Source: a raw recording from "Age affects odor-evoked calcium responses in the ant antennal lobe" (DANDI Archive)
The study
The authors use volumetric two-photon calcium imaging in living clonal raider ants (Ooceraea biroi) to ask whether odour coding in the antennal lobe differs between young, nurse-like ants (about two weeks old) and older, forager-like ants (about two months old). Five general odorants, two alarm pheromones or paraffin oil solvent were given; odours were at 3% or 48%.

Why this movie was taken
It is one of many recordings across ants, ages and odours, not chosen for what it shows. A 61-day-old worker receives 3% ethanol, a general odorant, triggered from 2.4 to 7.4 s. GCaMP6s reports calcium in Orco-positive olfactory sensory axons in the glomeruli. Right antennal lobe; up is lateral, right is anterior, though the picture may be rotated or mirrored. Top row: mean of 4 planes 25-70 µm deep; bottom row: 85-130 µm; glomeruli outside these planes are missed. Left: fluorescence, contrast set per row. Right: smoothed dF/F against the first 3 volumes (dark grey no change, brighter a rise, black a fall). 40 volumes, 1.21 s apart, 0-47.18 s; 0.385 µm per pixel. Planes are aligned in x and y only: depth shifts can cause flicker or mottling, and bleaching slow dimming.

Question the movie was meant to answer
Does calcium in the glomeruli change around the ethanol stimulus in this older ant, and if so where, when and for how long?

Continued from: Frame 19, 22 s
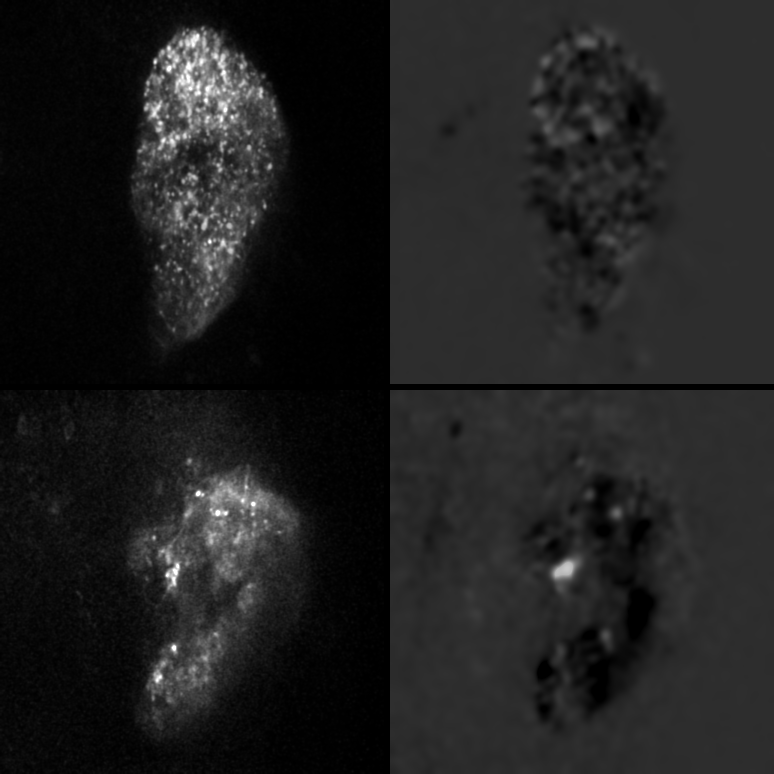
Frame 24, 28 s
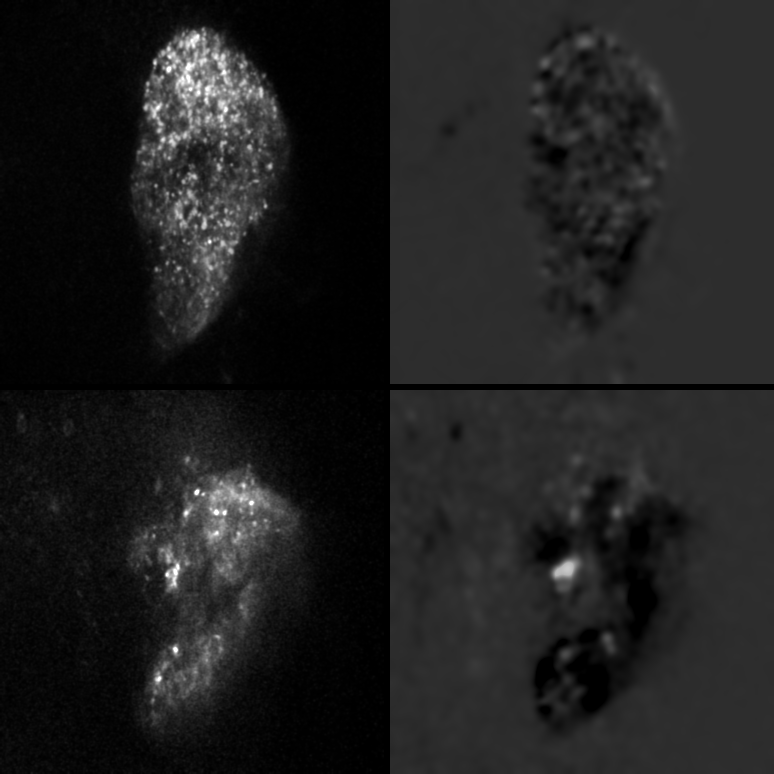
The antennal lobe is now staying displaced in its deep neuropil, where earlier losses reversed within a few volumes, and about 20 s after the ethanol command ended no odour response is identifiable. The long margin never refills. Loss spreads through the medial lobule and into the upper outer corner, and the round glomerulus finally blurs into its surroundings. Brief movements continue on top: a thin rim of gain follows the upper and outer border for about two volumes, then largely fades, while loss along the superficial medial flank appears abruptly and eases more slowly. Slow depth drift plus recurrent contractions probably explains this. Bleaching should dim the neuropil more evenly.

The candidate rise in the opposite deep cluster holds its shape and brightness as the adjoining puncta dim by about a quarter, so that total fluorescence across the whole cluster barely changes. A punctum-sized gain in the upper lobule persists similarly, over bright puncta. Two halves of one cluster changing in opposite directions shifts me back from the sustained calcium I kept open at 21 s towards puncta carried into the planes, though tonic firing remains possible; constancy by itself would fit either.

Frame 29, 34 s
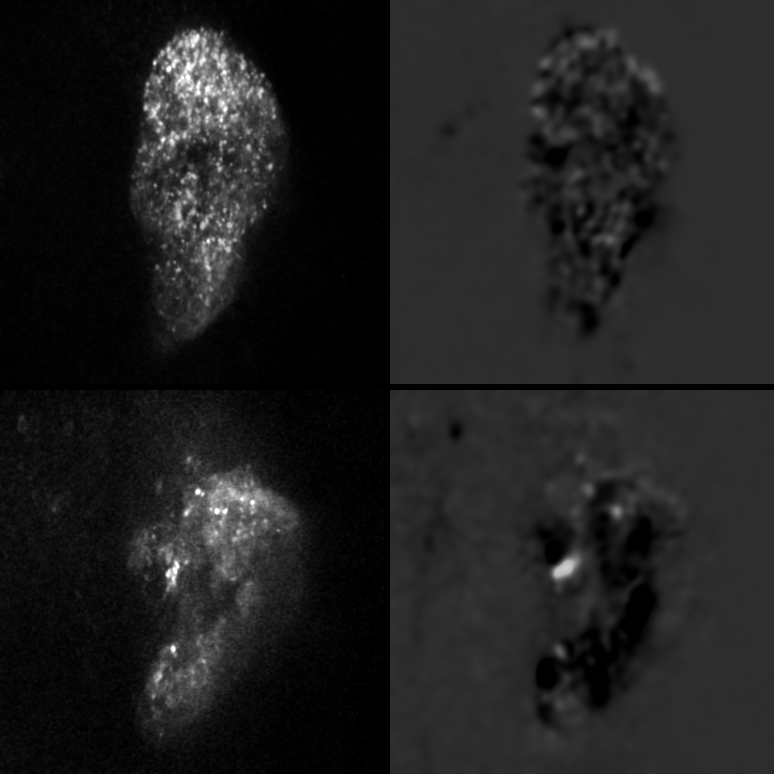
The antennal lobe remains displaced and is still being rocked, and about 26 s after the ethanol command ended its sensory terminals show no identifiable odour response. In the deep neuropil, loss along the long margin thins over several volumes, then returns within one as a band joined to the medial lobule. Within that lobule the loss moves from its tip towards the margin while the tip partly refills. The round glomerulus is distinct again, so its blurring by 28 s was another passing shift, not a final loss. Superficially, loss deepens at the medial tip as the faint profiles beyond it disappear. Contractions superimposed on a slow depth or tilt change probably explain this better than inhibition.

The candidate rise in the opposite deep cluster stays bright but narrows into an oblique streak around 33 s, dipping for that one volume just as the round glomerulus refills, then recovers as the glomerulus is lost again. Opposite, simultaneous swings at two separate sites favour bright puncta moving with the tissue, although tonic calcium in shifting terminals remains possible.

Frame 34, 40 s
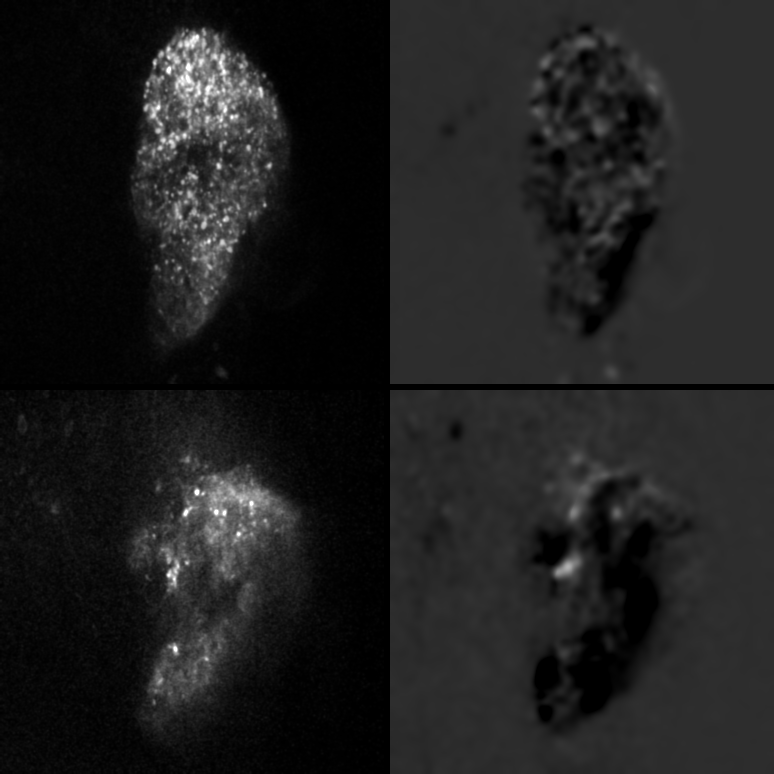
The antennal lobe shifts again and its superficial medial part now stays displaced, while about 32 s after the ethanol command ended its sensory terminals show no identifiable odour response. Along the superficial medial flank, scattered losses merge within about one volume, near 38 s, into a continuous band that persists, and faint profiles reappear beyond the tip. In the deep neuropil, loss along the long margin widens, narrows and separates from the medial lobule, then rejoins it by 40 s. Recurrent contractions on top of a lasting tilt or depth change fit this better than inhibition.

The candidate rise in the opposite deep cluster holds until about 35 s, then dims over the next several volumes, from roughly 140% to just over 80% by 40 s. The decline begins a volume before the superficial band forms and continues as small gains strengthen along the upper inner border. This overlap in timing further favours bright puncta moving partly out of the planes, although a coincident fall in tonic calcium cannot be excluded.

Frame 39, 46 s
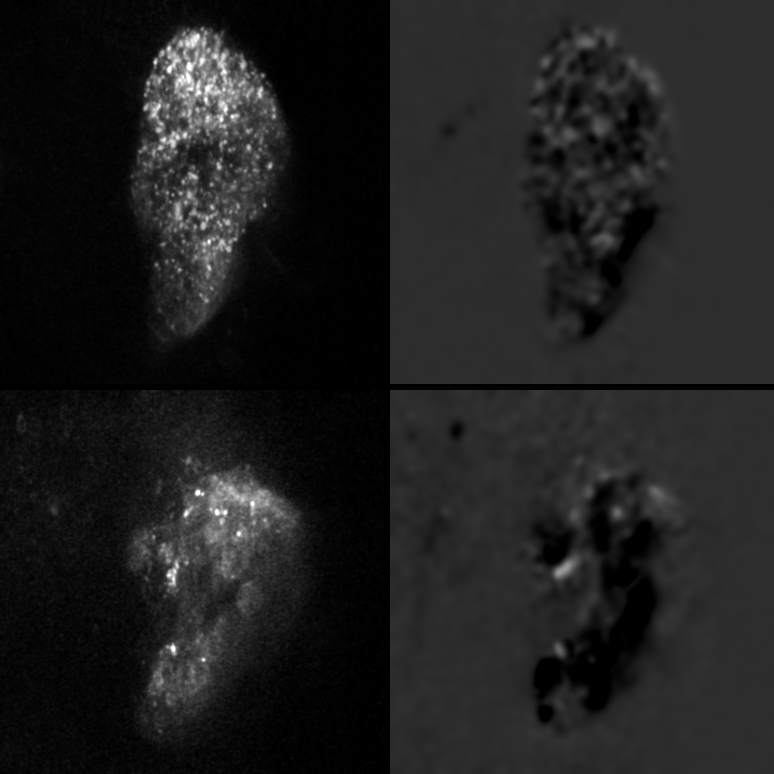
The antennal lobe stays displaced as the recording nears its end, about 39 s after the ethanol command ended, and its sensory terminals still show no identifiable odour response. In the superficial neuropil, the loss along the medial flank persists but narrows and breaks up, while the faint profiles beyond the tip vanish within one volume. In the deep neuropil, loss along the long margin separates partly from the medial lobule, then rejoins it in the last volume as the round glomerulus stands out again and the upper outer corner gains signal. Recurrent contractions on a lasting depth or tilt change remain the likeliest cause.

The candidate rise in the opposite deep cluster keeps weakening and narrows by 44–45 s into an oblique streak like the one seen around 33 s. A recurring outline as the tissue shifts further favours bright puncta moving through the planes over tonic calcium. Overall, 3% ethanol evoked no convincing calcium rise here, but movement could hide a weak or brief response, and unimaged glomeruli remain untested.

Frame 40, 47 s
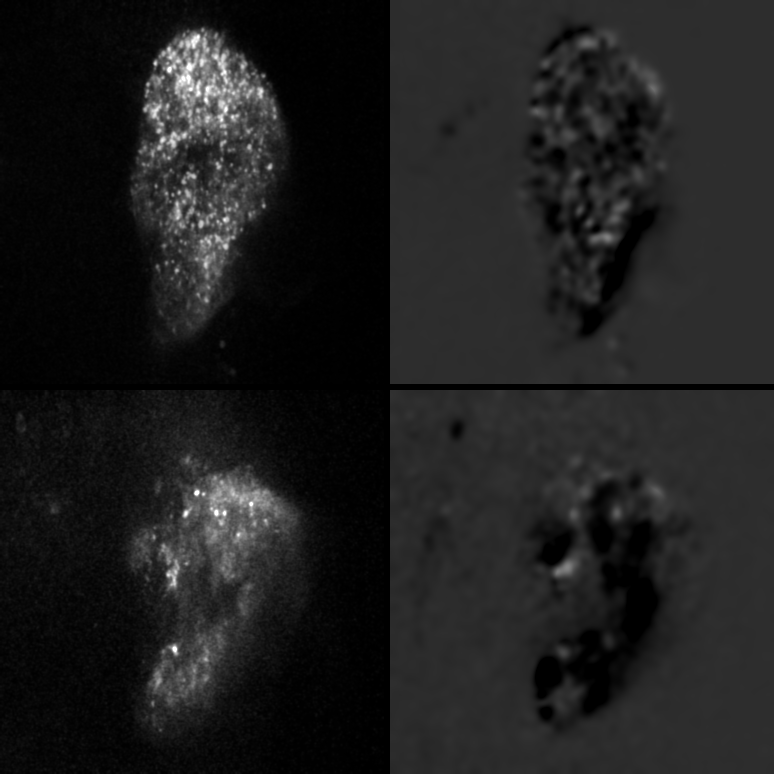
The antennal lobe makes one more shift in the final volume, about 40 s after the ethanol command ended, and its sensory terminals still show no identifiable odour response. Superficially, the broken loss along the medial flank rejoins into a continuous band as faint profiles return beyond the tip, the pairing also seen near 40 s; the narrowing I noted at 46 s was therefore a passing shift rather than recovery. In the deep neuropil, the round glomerulus blurs again, the gain at the upper outer corner shrinks, and the long-margin loss partly separates from the medial lobule. Repeated return to similar arrangements fits recurrent contractions, probably of gut or muscle, on a lasting depth or tilt change.

The candidate rise in the opposite deep cluster changes from a streak to a dimmer wedge as the lobe moves, again favouring displaced puncta over tonic calcium. This ant thus gives no convincing evidence of ethanol-evoked calcium, but motion prevents calling it a true non-response.

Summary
Orco-positive sensory neurons carry odour signals from the antenna to glomeruli, where calcium entry triggers transmitter release onto projection neurons and local interneurons. GCaMP6s reports that presynaptic calcium, so a response should brighten whole glomeruli in place. Instead, the antennal lobe moved. Shifts began around the 2.4 s trigger and became largest near 5 s. By 8 s the superficial neuropil had settled not where it started but close to the arrangement it took briefly at the trigger, and it never returned to its start. In the deep neuropil, signal along the long margin was repeatedly lost and regained, and by 28 s it stayed displaced; from about 38 s the superficial medial flank also lost signal persistently. Gut, muscle or haemolymph pumping on a slow depth or tilt change probably explains this, although no cause is visible.

One small gain in the opposite deep cluster appeared around 5–6 s, reached roughly 70% by 7 s, sagged to 40% near 11 s, grew to about 140% by 18 s, held until about 35 s, then fell to about 60%. Its punctate structure, changing outline and dimming neighbour fit shifted bright puncta better than ethanol-driven calcium.

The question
The movie answers partly: dF/F changes around the stimulus, but no glomerulus shows a convincing ethanol-evoked calcium change, so no response onset or duration can be given. At 6 s, during odour, superficial rises and falls are finer than glomeruli, and deep losses and rims follow tissue edges. The only candidate is the opposite deep cluster, present at 6 and 13 s, brightest of these frames at 28 s and still present at 47 s. Its timing does not rule it out: in another older ant given 48% ethylpyrazine, a glomerulus brightened during the odour command, kept rising after it and stayed bright for about 40 s. That response filled a rounded area about 18 µm across, through strong movement; this one is a clump about 10 by 6 µm. In this same ant given the alarm pheromone 4-methyl-3-heptanone, what appears to be the same clump brightened by about half as the lobe shifted, so its gain is not specific to ethanol. A strong, whole-glomerulus, sustained response is therefore unlikely in the imaged planes; motion could hide a weak, brief or inhibitory one, and unimaged glomeruli remain untested.

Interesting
1. The lobe moves repeatedly and returns to similar arrangements: its superficial puncta at 8 s match 2 s, and its deep clusters at 15 s match 7 s. This suggests recurrent internal contractions. I am fairly confident of movement but not of its source, or of any link to ethanol. Filming the body and gut, with a calcium-insensitive marker and solvent trials, would test both.

2. The deep-cluster gain lasts about 40 s and survives some large shifts, while adjoining puncta lose signal so that the whole cluster changes little. Around 33 s it dips just as the round glomerulus refills. Puncta entering the planes is likelier; tonic firing, a prolonged odour response or disinhibition is possible. Three-dimensional registration with a structural marker, repeated no-odour trials and antennal nerve silencing would separate these.

3. Bright puncta in the upper deep lobule remain conspicuous at 28 and 47 s while surrounding neuropil dims. They could be axonal swellings, clumped indicator or autofluorescent lysosomal material in this 61-day-old ant. Their presence is certain, their identity and any relation to age speculative. Comparing young and old ants, unlabelled siblings, and synaptic and lysosomal staining would help.

